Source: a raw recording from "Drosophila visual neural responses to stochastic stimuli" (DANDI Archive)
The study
The authors image neurons of the motion-detection circuit in the optic lobe of living Drosophila during visual stimulation. They alter ion channel expression in single cell types to ask how the timing of excitatory and inhibitory inputs affects the speed tuning of direction-selective T4 and T5 cells. Tm3 cells are excitatory medulla inputs to T4.

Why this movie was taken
It is a control (Tm3_ArcLD, female, no manipulation listed) in a collection that also has flies with slowpoke potassium channel RNAi in Tm3. One panel shows two-photon fluorescence (930 nm excitation) of the voltage indicator ArcLight in Tm3, which dims slightly on depolarisation. The clip is 195 frames, 0 to 59.69 s, about 0.31 s apart, each averaging 4 raw frames (5986-6765 of 10060). Times assume 13 Hz; the series header says 3 Hz, taken to be an error. Fast signals are blurred and voltage changes may be too small to see. The stimulus and its times during this clip are not stored. Stripes or uniform flicker are probably stray stimulus light. Frames appear already motion-corrected (possible black margins, jumps), with 1 px smoothing, fixed contrast, gamma 0.8 and 2x enlargement; bleaching is uncorrected. Scale is not recorded; orientation may be rotated or mirrored.

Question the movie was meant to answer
How does the fluorescence of ArcLight-labelled Tm3 neurons behave over time in a control fly in a visual-stimulus session, and does any change differ between parts of the field?

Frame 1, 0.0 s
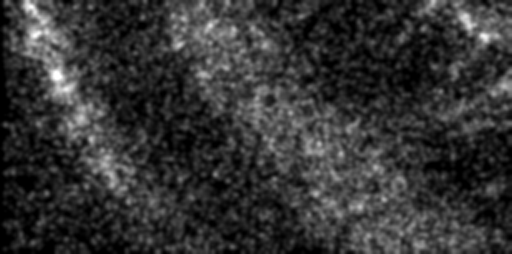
Tm3 neurons are columnar cells of the medulla, repeated across the eye's map, and they carry brightness increments to the direction-selective T4 cells. In other work, light hyperpolarises L1, the photoreceptors' target, which then releases less glutamate onto Tm3; Tm3 depolarises through relief of inhibition by glutamate-gated and also GABA-gated chloride channels (PMC6845231) and excites T4 dendrites in the deepest medulla layer. T4 compares this excitation with inputs of different timing, so the speed of Tm3's voltage response, shaped partly by potassium channels such as slowpoke, should affect speed tuning. This control fly shows Tm3 with its channels unmanipulated.

ArcLight sits in the Tm3 membrane and dims when the cell depolarises, so the signal maps where Tm3 has dense membrane. Neighbouring arbors merge into layers here: a narrow, beaded, strongly labelled band and, roughly parallel to it, a broader, fainter one, with labelled patches and streaks beyond. Tm3 has input arbors in layers such as M1 and M5 and outputs in M9/10 (PMC6845231), so the broader band is probably the distal arbor and the narrow one the output layer. The brightest spots are probably packed varicosities or stronger expression, not hyperpolarised cells. A single frame cannot reveal resting voltage or response; it provides only the baseline for later comparison.

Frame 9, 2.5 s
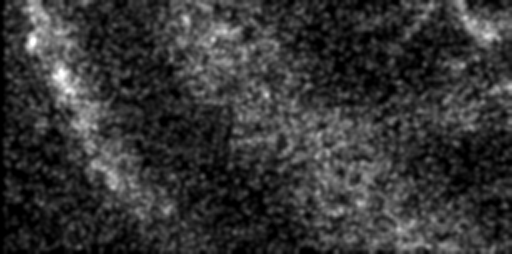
The Tm3 population shows no voltage change that stands out over these 2.5 s: both arbor layers keep their place and overall brightness, with no sustained dimming that would report a lasting, shared depolarisation. The brightest cluster in the narrow layer stays at nearly the same point along it, which supports the earlier reading of membrane-dense varicosities or strong expression there. In the broader layer the fine bright grains rearrange from one frame to the next, so they are mostly photon noise rather than single Tm3 terminals changing voltage.

This does not mean the cells are silent. In other work Tm3 responds to brightness increments with brief, transient depolarisations, and ArcLight usually changes by only a few percent. Averaging over about 0.3 s would blunt such responses, and if a moving pattern reached neighbouring columns at different times, their signals would partly cancel across a layer.

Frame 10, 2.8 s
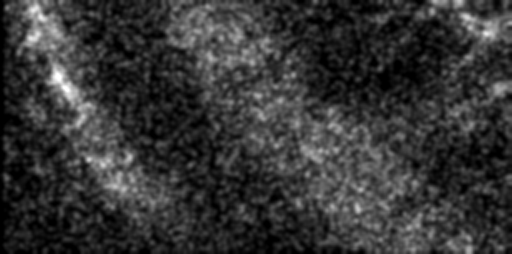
The Tm3 neurons show no voltage change that can be separated from noise over this third of a second. Both arbor layers keep their course, and the membrane-dense cluster in the narrow layer stays bright in the same place, as expected of a fixed arbor rather than a passing response. The broader layer's inner border looks different, but at 2.5 s that border had straight, right-angled edges that no arbor would make and that are gone at 2.8 s. Block-wise motion correction probably caused them, so this is not Tm3 membrane being gained or lost, or a local depolarisation.

One interval this short cannot rule out a response. ArcLight in other preparations reports depolarisation within tens of milliseconds, so a brief Tm3 transient could begin and largely end within one averaged frame, leaving a dimming of a few percent, smaller than the grain here. A real response should recur in the same columns or layer.

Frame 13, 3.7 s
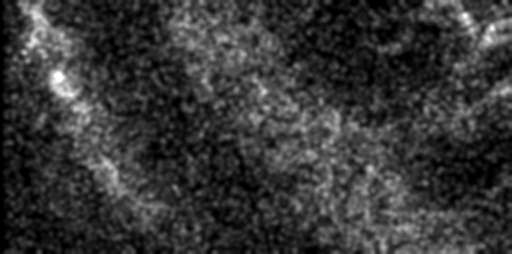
The Tm3 neurons still show no sustained voltage change in either arbor layer over this 0.9 s. A shared depolarisation should dim a layer while leaving its shape alone. Instead, the dense cluster in the narrow layer stays bright throughout, and the broader layer's grains rearrange from frame to frame without a lasting dimming, so neither layer separates from the other as a responder.

The clearest difference lies beyond the broader layer, where the labelled patch near the edge sharpens into thin streaks that nearly meet by 3.7 s. These are probably Tm3 neurites: averaged over these frames, continuous processes lie along the same lines, and they stay brighter than their surroundings in every frame. Neurites would not be expected to grow or rearrange this fast, and the arbors do not visibly move, so the changing outline is most simply photon noise on a faint, fixed process. Single spots are therefore weaker evidence here than whole-layer averages.

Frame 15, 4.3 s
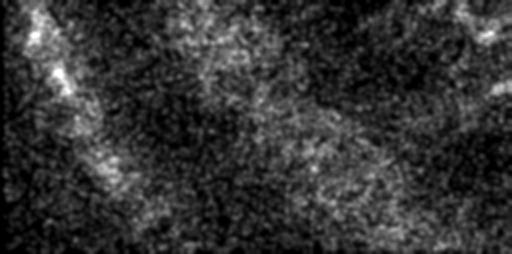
The Tm3 neurons show no voltage change that stands out in either layer, but the narrow layer's structure is easier to read. By 4.3 s its labelled membrane breaks into patches along the layer, and several of them were also bright at 3.7 and 4.0 s. They are probably fixed, membrane-rich arbors or varicosities. Tm3 repeats once per medulla column, but these patches lie at clearly unequal distances and no scale is recorded, so they cannot be matched to columns.

The densest cluster keeps its position while its outline goes from hooked to elongated, and a patch further up the layer stands out most in the last frame. ArcLight would brighten if Tm3 hyperpolarised, but that patch lies on membrane that is already bright when the three frames are averaged, so photon noise on a fixed arbor is likelier. The streaks beyond the broader layer have also shrunk to compact spots, again too fast for neurite growth and as expected of a faint process sampled with few photons.

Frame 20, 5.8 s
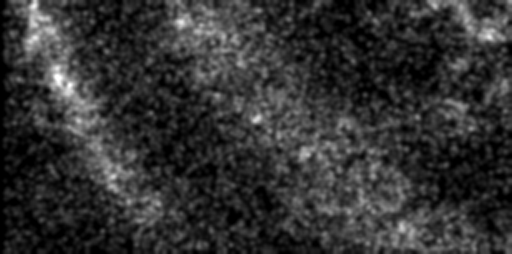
The Tm3 neurons still show no sustained voltage change in either arbor layer. The broader layer's grains reshuffle in every frame, and its slightly fainter look at 5.8 s, about 4% below its mean in one frame, is within the range of that flicker, so it cannot be read as depolarisation. Unlike a calcium signal, which can build up over repeated responses, ArcLight follows membrane potential, so brief responses would leave little lasting trace at this frame rate.

The narrow layer's dense cluster holds its place, and although the gaps between its patches seem to fill in by 5.8 s, averaging the interval leaves the upper patch, the cluster and a dimmer patch further along all distinct. The more continuous look is therefore noise over fixed, membrane-rich arbor.

Beyond the broader layer, one labelled spot draws out into a faint streak and then fades, while the brighter neurite-like patch nearby persists. Such a local change of shape is no larger than photon noise produces on an unchanging process.

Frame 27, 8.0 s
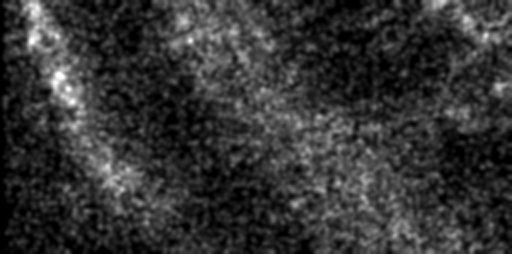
The Tm3 neurons show no sustained voltage change in either arbor layer over these 2.2 s. The ring-like outline in the broader layer at 5.8 s loses its sharp, closed form at once, so that form was mostly noise. Yet when the later frames are averaged, curved rims of Tm3 membrane around fainter centres remain in this part of the layer, so its texture includes real, fixed arbor.

The narrow layer keeps its dense cluster, and a second, dimmer patch further along stays near the same place, even when the membrane between them fades around 7 s. Both probably mark fixed, membrane-rich varicosities or stronger expression.

Beyond the broader layer, thin streaks sharpen at 6.5 to 7.4 s, one reaching toward that layer, then shrink to spots by 8.0 s. Their return on the lines seen at 3.7 s, and their continuity when the interval is averaged, strengthen the case for fixed Tm3 neurites. Photon noise is enough to break them up in single frames, without growth or voltage change.

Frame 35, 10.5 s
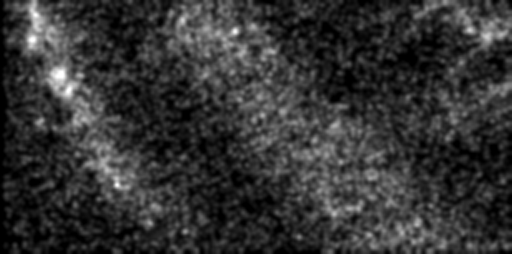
The Tm3 neurons again show no sustained voltage change in either arbor layer. Bright points in the broader layer at 8.3 s and a short arc at 10.2 s each last one sampled frame, so they look like photon noise rather than single terminals hyperpolarising.

Beyond the broader layer, an oblique process between the bright patch and fainter membrane nearby shows at 8.3 to 9.2 s, seems lost at 9.5 s with a compact spot near its course, and is clear along the same line at 10.2 s. Its line stays brighter than its surroundings even at 9.5 s, so this is a fixed Tm3 neurite. It lies on the far side of the broader layer from the narrow one. If the narrow layer is the proximal output arbor, this is more likely a fibre toward the cell bodies than an axon heading for the lobula, but that is a guess.

At 9.5 s the narrow layer also looks smoother, with its dense cluster more compact, and it is patchy again by 10.2 s. Photon noise on fixed arbor explains this; depolarisation should dim membrane without redrawing it.

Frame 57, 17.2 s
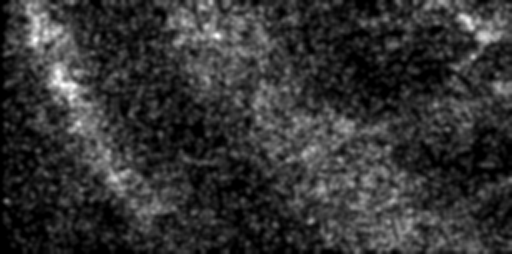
The Tm3 neurons show no sustained voltage change over these 6.7 s: neither arbor layer dims steadily relative to the other, and the narrow layer's dense cluster stays bright in place. Bleaching is not evident either, so ArcLight's baseline looks fairly stable over this stretch. The broader layer seems to thin partway along at 11.7 and 17.2 s but is more continuous at 12.6 and 15.1 s, so that is no lasting depolarisation of the columns there.

Beyond that layer, the oblique process is faint at 13.8 s but clear from 15.1 to 17.2 s, meeting the bright patch in a fork. Averaged over the interval, the whole fork is continuous and fixed; it may be a branch point or two overlapping cells' neurites. Other fine processes become visible in the same average, some running from this region to the broader layer and a few, fainter, crossing the gap between the two layers, as expected if the same Tm3 cells arborise in both. A second streak sharpens at 16.0 s and shrinks to a spot by 17.2 s, but it too persists in the average, so photon noise explains the change.

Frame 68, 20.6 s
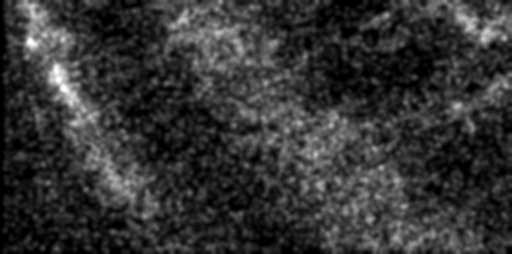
The Tm3 neurons show no sustained voltage change in either arbor layer. The broader layer's brightest points, at 17.8 s, are gone by 18.5 s, and its overall level does not drift beyond the frame-to-frame flicker. The narrow layer keeps its dense cluster, and a smaller bright spot beyond a dimmer gap recurs from 18.5 s onward, so it is probably another fixed, membrane-rich varicosity.

Beyond the broader layer, the oblique process fades at 19.1 s, is clearer along its old line at 19.4 to 20.0 s and is hard to see at 20.6 s, while the neighbouring streak looks longer at 19.1 and 20.6 s than at 19.4 s. Neither disappears: along their lines both stay brighter than their surroundings in every frame, and both are continuous when the interval is averaged. The apparent exchange is therefore probably chance in a photon-limited signal. Opposite voltage changes are less likely, because ArcLight's few-percent signal would not make whole neurites vanish.

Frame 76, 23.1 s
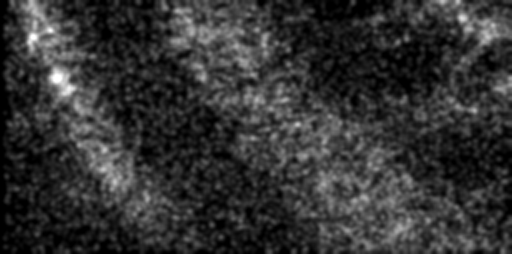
The Tm3 neurons show no sustained voltage change in either arbor layer over these 2.5 s. The broader layer's ring-like outline at 21.8 s looks lost by 22.2 s, but the other frames averaged without it still show a rim of membrane around a fainter centre at the same place. It is therefore probably fixed Tm3 arbor that single frames rarely resolve. The straight horizontal seams crossing this layer at 21.5 and 23.1 s fit motion correction rather than membrane. The narrow layer's dense cluster goes from elongated to two spots to a compact point without leaving its place, and the spot beyond the gap weakens at 22.2 to 22.8 s, then recovers. Photon noise explains this better than local depolarisation, though a small voltage signal could be hidden in it.

Beyond the broader layer, the oblique process is faint at first, is clearer from 21.8 s and curves from the bright patch toward nearby membrane by 23.1 s. At 22.2 s it and the neighbouring streak are visible together, as expected of two fixed neurites with independent noise.

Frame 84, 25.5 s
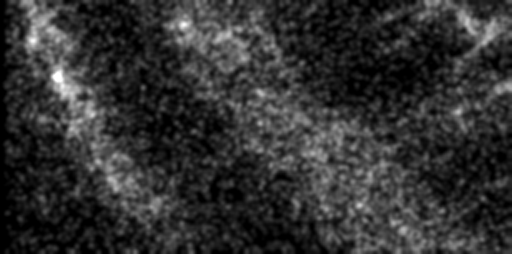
The Tm3 neurons show no sustained voltage change in either arbor layer over these 2.4 s. The broader layer's grains reshuffle throughout, and a point at its upper end flares at 25.5 s. That point lies on a spot already brighter than its surroundings when the preceding frames are averaged, so it is probably fixed, membrane-rich arbor caught on an upward fluctuation rather than a terminal newly hyperpolarising. The narrow layer's dense cluster stays in place, while membrane further along it fades and recovers without a lasting trend.

Beyond the broader layer, the oblique process looks broken around 24.0 to 25.2 s, then runs unbroken into the bright patch at 25.5 s in a fork like the one at 15.1 to 17.2 s. Recurrence of the whole fork after about 8 s fits fixed Tm3 neurites, either branching or overlapping. The neighbouring streak is drawn out at 24.0 to 25.2 s and spotty at 25.5 s, but both processes stay brighter than their surroundings in every frame, so photon noise is enough to explain their changing look.

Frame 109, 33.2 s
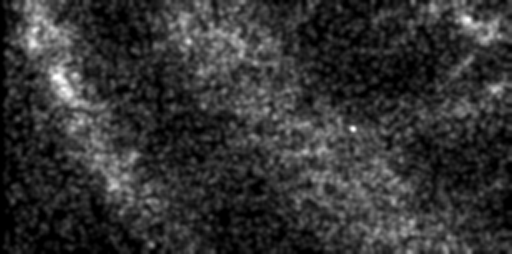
The Tm3 neurons show no sustained voltage change in either arbor layer over these 7.7 s: neither dims steadily relative to the other, and no bleaching is obvious. The narrow layer's dense cluster stays in place, and a dimmer patch further along recurs from 28.0 s onward, supporting fixed, membrane-rich varicosities. The point at the broader layer's upper end is less intense after 25.5 s, but a bright spot stays there when the following frames are averaged, so the flare was noise on real, membrane-dense arbor. The very bright point at 33.2 s has no such spot beneath it, and such isolated brightening is more likely detector noise than one terminal hyperpolarising.

Beyond the broader layer, the oblique process is clear at 28.0 s, hard to see at 30.8 to 32.0 s and plain on its old line at 33.2 s, apparently detached from the bright patch. Averaged over the interval it is continuous with the patch, so the detachment is only apparent: a fixed neurite sampled with few photons would look this way.

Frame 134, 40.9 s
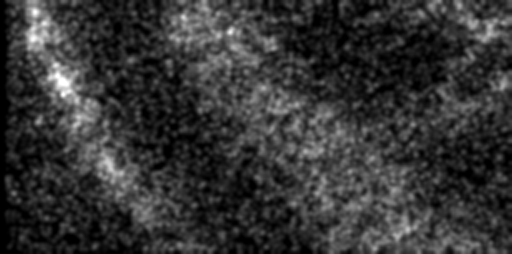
The Tm3 neurons show no sustained voltage change in either arbor layer over these 7.7 s. The narrow layer's dense cluster weakens at 34.5 s, while membrane further along reads as a more continuous band, then recovers and stays bright. A depolarisation confined to the cluster could dim it, but the dip lasts one frame, is within the cluster's usual flicker, and leaves the layer as a whole at its mean level, so noise fits better. The broader layer keeps its course and overall level as its grains reshuffle. The very bright point at 33.2 s is gone by 34.5 s, and another at this layer's border appears only at 39.7 s, so neither points to a lasting local hyperpolarisation.

Beyond that layer, the oblique process is hard to see from 34.5 to 36.9 s, shows at 38.5 s and meets the bright patch in a fork at 39.7 s before fading at 40.9 s. Along its line the membrane stays brighter than its surroundings throughout, which again fits a fixed Tm3 neurite near the noise limit of single frames.

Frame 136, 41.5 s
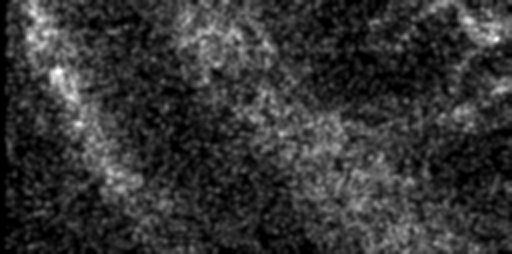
The Tm3 neurons show no sustained voltage change in either arbor layer over this 0.6 s. The narrow layer's dense cluster looks more compact and dimmer by 41.5 s, but it stays in place and such single-frame drops are within reach of photon noise, so it cannot be read as depolarisation. The dimmer patch further along is still present in every frame, again fitting a fixed, membrane-rich varicosity. The broader layer keeps its course while its grains reshuffle.

Beyond that layer, the oblique process, faint at 40.9 s, joins the bright patch in a clear fork at 41.2 s, then seems to detach as a short curve by 41.5 s. A neurite would not be expected to disconnect in 0.3 s, and its line is as bright at 41.5 s as at 41.2 s, so this supports a fixed process blurred by noise. Another thin, broken streak shows on the far side of the patch at 41.5 s; its line is also brighter than its surroundings in the two frames before, so it is probably a further Tm3 neurite.

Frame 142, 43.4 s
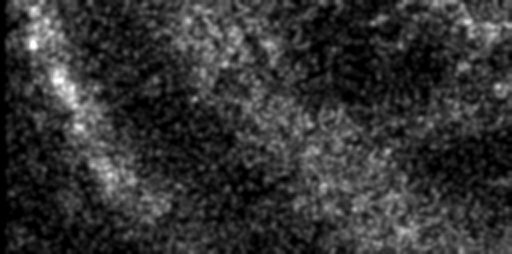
The Tm3 neurons show no sustained voltage change in either arbor layer over these 1.9 s. The narrow layer's dense cluster, dimmer and more compact at 41.5 s, is bright again from 41.8 s and stays in place, so that dip was flicker rather than a lasting depolarisation. A second bright point toward the layer's upper end shows at 41.8 to 42.2 s, weakens at 42.5 to 42.8 s and is sharp again by 43.4 s. Its return to the same place marks another fixed, membrane-rich varicosity. Bright spots in the broader layer shift or vanish within a frame or two, but the short bar at 42.5 s lies on membrane that is also brighter than its surroundings in the other frames, so it is real, densely labelled Tm3 arbor.

Beyond that layer, the oblique process is visible at 41.8 and 42.2 s, then faint, leaving a spot near its course at 43.4 s. The far-side streak from 41.5 s appears only as short fragments at 43.1 to 43.4 s, but its line is continuous when the interval is averaged, which supports a further fixed Tm3 neurite.

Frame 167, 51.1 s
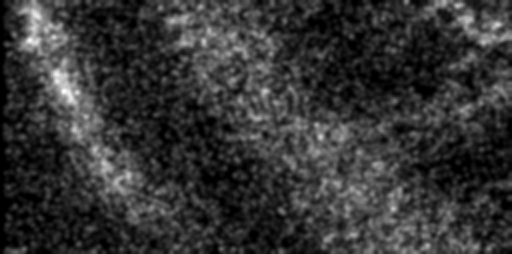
The Tm3 neurons show no sustained voltage change in either arbor layer over these 7.7 s: neither dims steadily relative to the other, and no bleaching is obvious. The narrow layer's dense cluster stays bright in place, compact at 45.8 to 47.4 s and more drawn out by 51.1 s. The sharp upper point at 43.4 s seems to soften into a broader patch, but averaging the interval leaves a compact spot near that point within a wider labelled area, so a membrane-rich varicosity on fixed arbor remains the better reading. The broader layer looks thinner partway along at 48.6 s but has filled in again by 51.1 s, so those columns show no lasting depolarisation; the fine parallel ripples there at 51.1 s are probably noise or motion correction.

Beyond that layer, the oblique process forks clearly from the bright patch at 48.6 s and is fainter by 51.1 s. The neighbouring streak reaches toward the broader layer at 47.4 s, is mostly a short bright segment at 48.6 s, and lengthens again by 51.1 s. Both are continuous in the interval average, as expected of fixed Tm3 neurites whose faint parts sink into noise in single frames.

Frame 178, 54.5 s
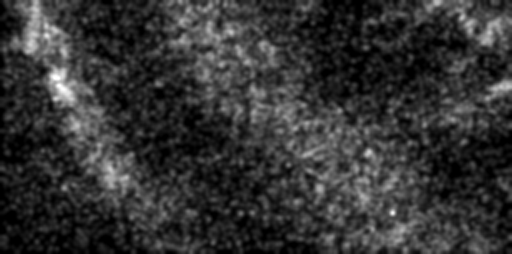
The Tm3 neurons show no sustained voltage change in either arbor layer over these 3.4 s. The narrow layer's dense cluster tightens at 52.3 to 52.9 s and broadens again without leaving its place, while the upper patch and the dimmer patch further along persist, again fitting fixed, membrane-rich arbor. The very bright point at this layer's upper end at 53.2 s lies on a spot that is bright in the other frames too, so it is a fixed varicosity caught on an upward fluctuation. The one in the broader layer at 54.5 s shows in one frame only, more like detector noise than a terminal hyperpolarising.

The broader layer's grains keep reshuffling, but a small patch near its lower end recurs at nearly the same place from 51.7 s onward and stands out clearly in the average. It is denser Tm3 membrane, so not all of this layer's texture is noise.

Beyond that layer, the oblique process shows only fragments near its line at 51.7 s, forks from the bright patch at 53.8 s and is hard to see by 54.5 s. The neighbouring streak is also drawn out at 53.8 s; both fit fixed neurites close to the noise limit.

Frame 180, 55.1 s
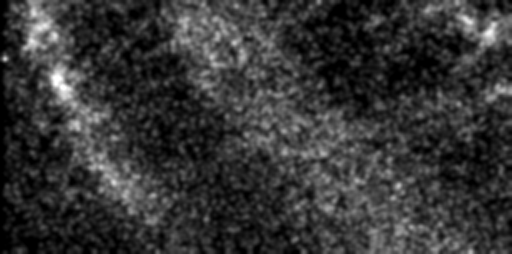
The Tm3 neurons show no sustained voltage change in either arbor layer over this 0.6 s. The narrow layer's dense cluster goes from two lobes to a more compact form and back by 55.1 s without leaving its place. The patch further along spreads into a longer band, which a uniform dimming or brightening of ArcLight would not do. The very bright point in the broader layer at 54.5 s is gone by 54.8 s, so it was probably detector noise. The small patch near that layer's lower end seems to blend into grain by 55.1 s, but averaging the three frames leaves it as far above its surroundings as before, so denser membrane there remains the better reading.

Beyond that layer, the oblique process, hard to see at 54.5 s, runs from the bright patch along its old line at 54.8 s and looks like a short stub at 55.1 s. Its line is no dimmer at 55.1 s than at 54.8 s, so the stub is a matter of noise along a fixed neurite, not retraction or a voltage change.

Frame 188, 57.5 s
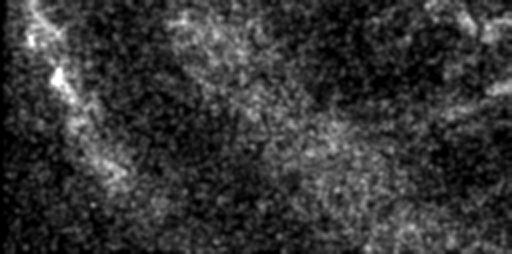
The Tm3 neurons show no sustained voltage change in either arbor layer over these 2.4 s. The narrow layer's dense cluster softens and spreads at 55.4 s, is beaded and bright again by 56.0 s and compact at 56.3 s, just when the upper patch blurs; both are distinct again by 56.6 s. Depolarisation could dim the cluster, but ArcLight's few-percent change would not also redraw its outline, so photon noise over fixed arbor is likelier. The broader layer's grains reshuffle without a lasting drop in level.

Beyond that layer, the oblique process runs from the bright patch at 56.0 and 56.6 s and is very faint by 57.5 s, while the neighbouring streak is drawn out toward the broader layer at 56.0 s and most clearly at 57.5 s. Both remain brighter than their surroundings in every frame. On the patch's far side, a thin streak at 55.4 s and a bent one at 56.3 s follow lines that are continuous when the interval is averaged, so further fixed Tm3 neurites lie there.

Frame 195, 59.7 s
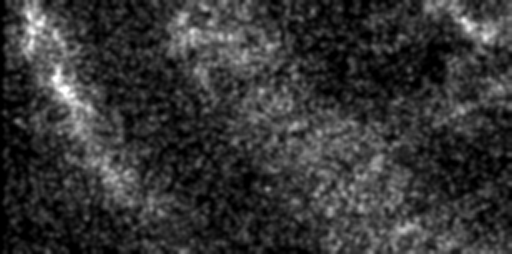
The Tm3 layers end the clip with a small, shared brightening: from 57.5 s the narrow layer sits about 3% and the broader layer about 2% above its earlier mean. ArcLight brightens on hyperpolarisation, but the dark tissue between the layers rises by a similar fraction, so a change in illumination or in stray or out-of-focus light is at least as likely. The clip stops before it reverses.

The narrow layer's dense cluster dims and opens into a ring-like outline at 57.8 s but is bright again by 58.2 s. The layer around it does not dim, so this is not a layer-wide depolarisation, and noise is likelier than a local one. Two adjoining lobes then recur at 58.2 to 59.1 s and at 59.7 s, and the average keeps both, so the cluster is probably two neighbouring varicosities.

Beyond the broader layer, the oblique process shows only fragments until it runs clearly from the bright patch at 59.4 s, then is faint again, as expected of a fixed neurite near the noise limit.

Over this minute, no part of the field separates as a voltage responder. Tm3 may still have responded: signals of a few percent would need layer averages aligned to stimulus times, which are missing here.

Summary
Tm3 neurons repeat across the medulla's columns and carry brightness increments to T4. In other work, light relieves glutamatergic and GABAergic inhibition downstream of L1, so Tm3 depolarises (PMC6845231) and excites T4. ArcLight in the Tm3 membrane dims slightly on depolarisation, but its resting brightness mainly follows membrane density and expression.

Here the Tm3 arbors form a narrow, densely labelled layer, probably the proximal output arbor, and a broader, fainter one, probably the distal arbor. From 0 to 59.7 s both kept their course and structure, with no measurable bleaching. Single-frame dips of the dense cluster at 34.5, 41.5 and 57.8 s recovered by the next frame. Neurites beyond the broader layer seemed to come and go, yet every 10 s average shows them continuous and in the same place, and an unchanging scene with photon noise would flicker as much. The movie shows a stable Tm3 arbor, but does not tell us whether its cells were electrically silent.

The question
The movie answers the question partly. Until about 57 s, Tm3 fluorescence was steady: layer averages varied by about 2% from frame to frame with little trend, and part of this flicker was shared with the dark tissue. In the last 2.5 s the narrow layer rose about 3% and the broader one about 2%. Dark tissue rose by a similar fraction, so hyperpolarisation cannot be separated from a change in light. Parts of the field differ in labelling density, but none separates as a voltage responder. Whether Tm3 responded to the stimulus is not answered: a layer-wide change of 3% lasting 2.5 s would usually have been detected, but smaller, briefer or column-by-column changes would not, and stimulus times are missing.

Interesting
First, two slowpoke-RNAi flies of this dataset show a clear 10 s cycle of about 3 to 4% in the labelled layers, possibly following a stimulus. Here the broader layer has only a weak 10 s component, about 0.6%, shared in phase with dark tissue. It could be a small response, but stray light or chance would look the same. The stimuli may have differed, so this is no evidence for an effect of slowpoke. Stimulus times would settle it.

Second, averaging reveals fixed structure in the broader layer that single frames hide: a ring-like rim of membrane, a short bar and a dense patch near its lower end. The rim could be arbor around a column or around an unlabelled profile; its cause is uncertain. A column marker with a known scale would test this. The narrow layer's patches are also fixed, but unevenly spaced, so they give no column count.

Third, the oblique process forks from the bright patch and joins a set of fine processes converging on the broader layer from its outer side, while fainter ones cross between the layers. I am confident that these are fixed Tm3 neurites. The outer ones are probably fibres toward the cell bodies, and the crossing ones link distal and proximal arbors. Whether the fork is one branching cell or two overlapping cells is open; sparse labelling with a z-stack would decide.

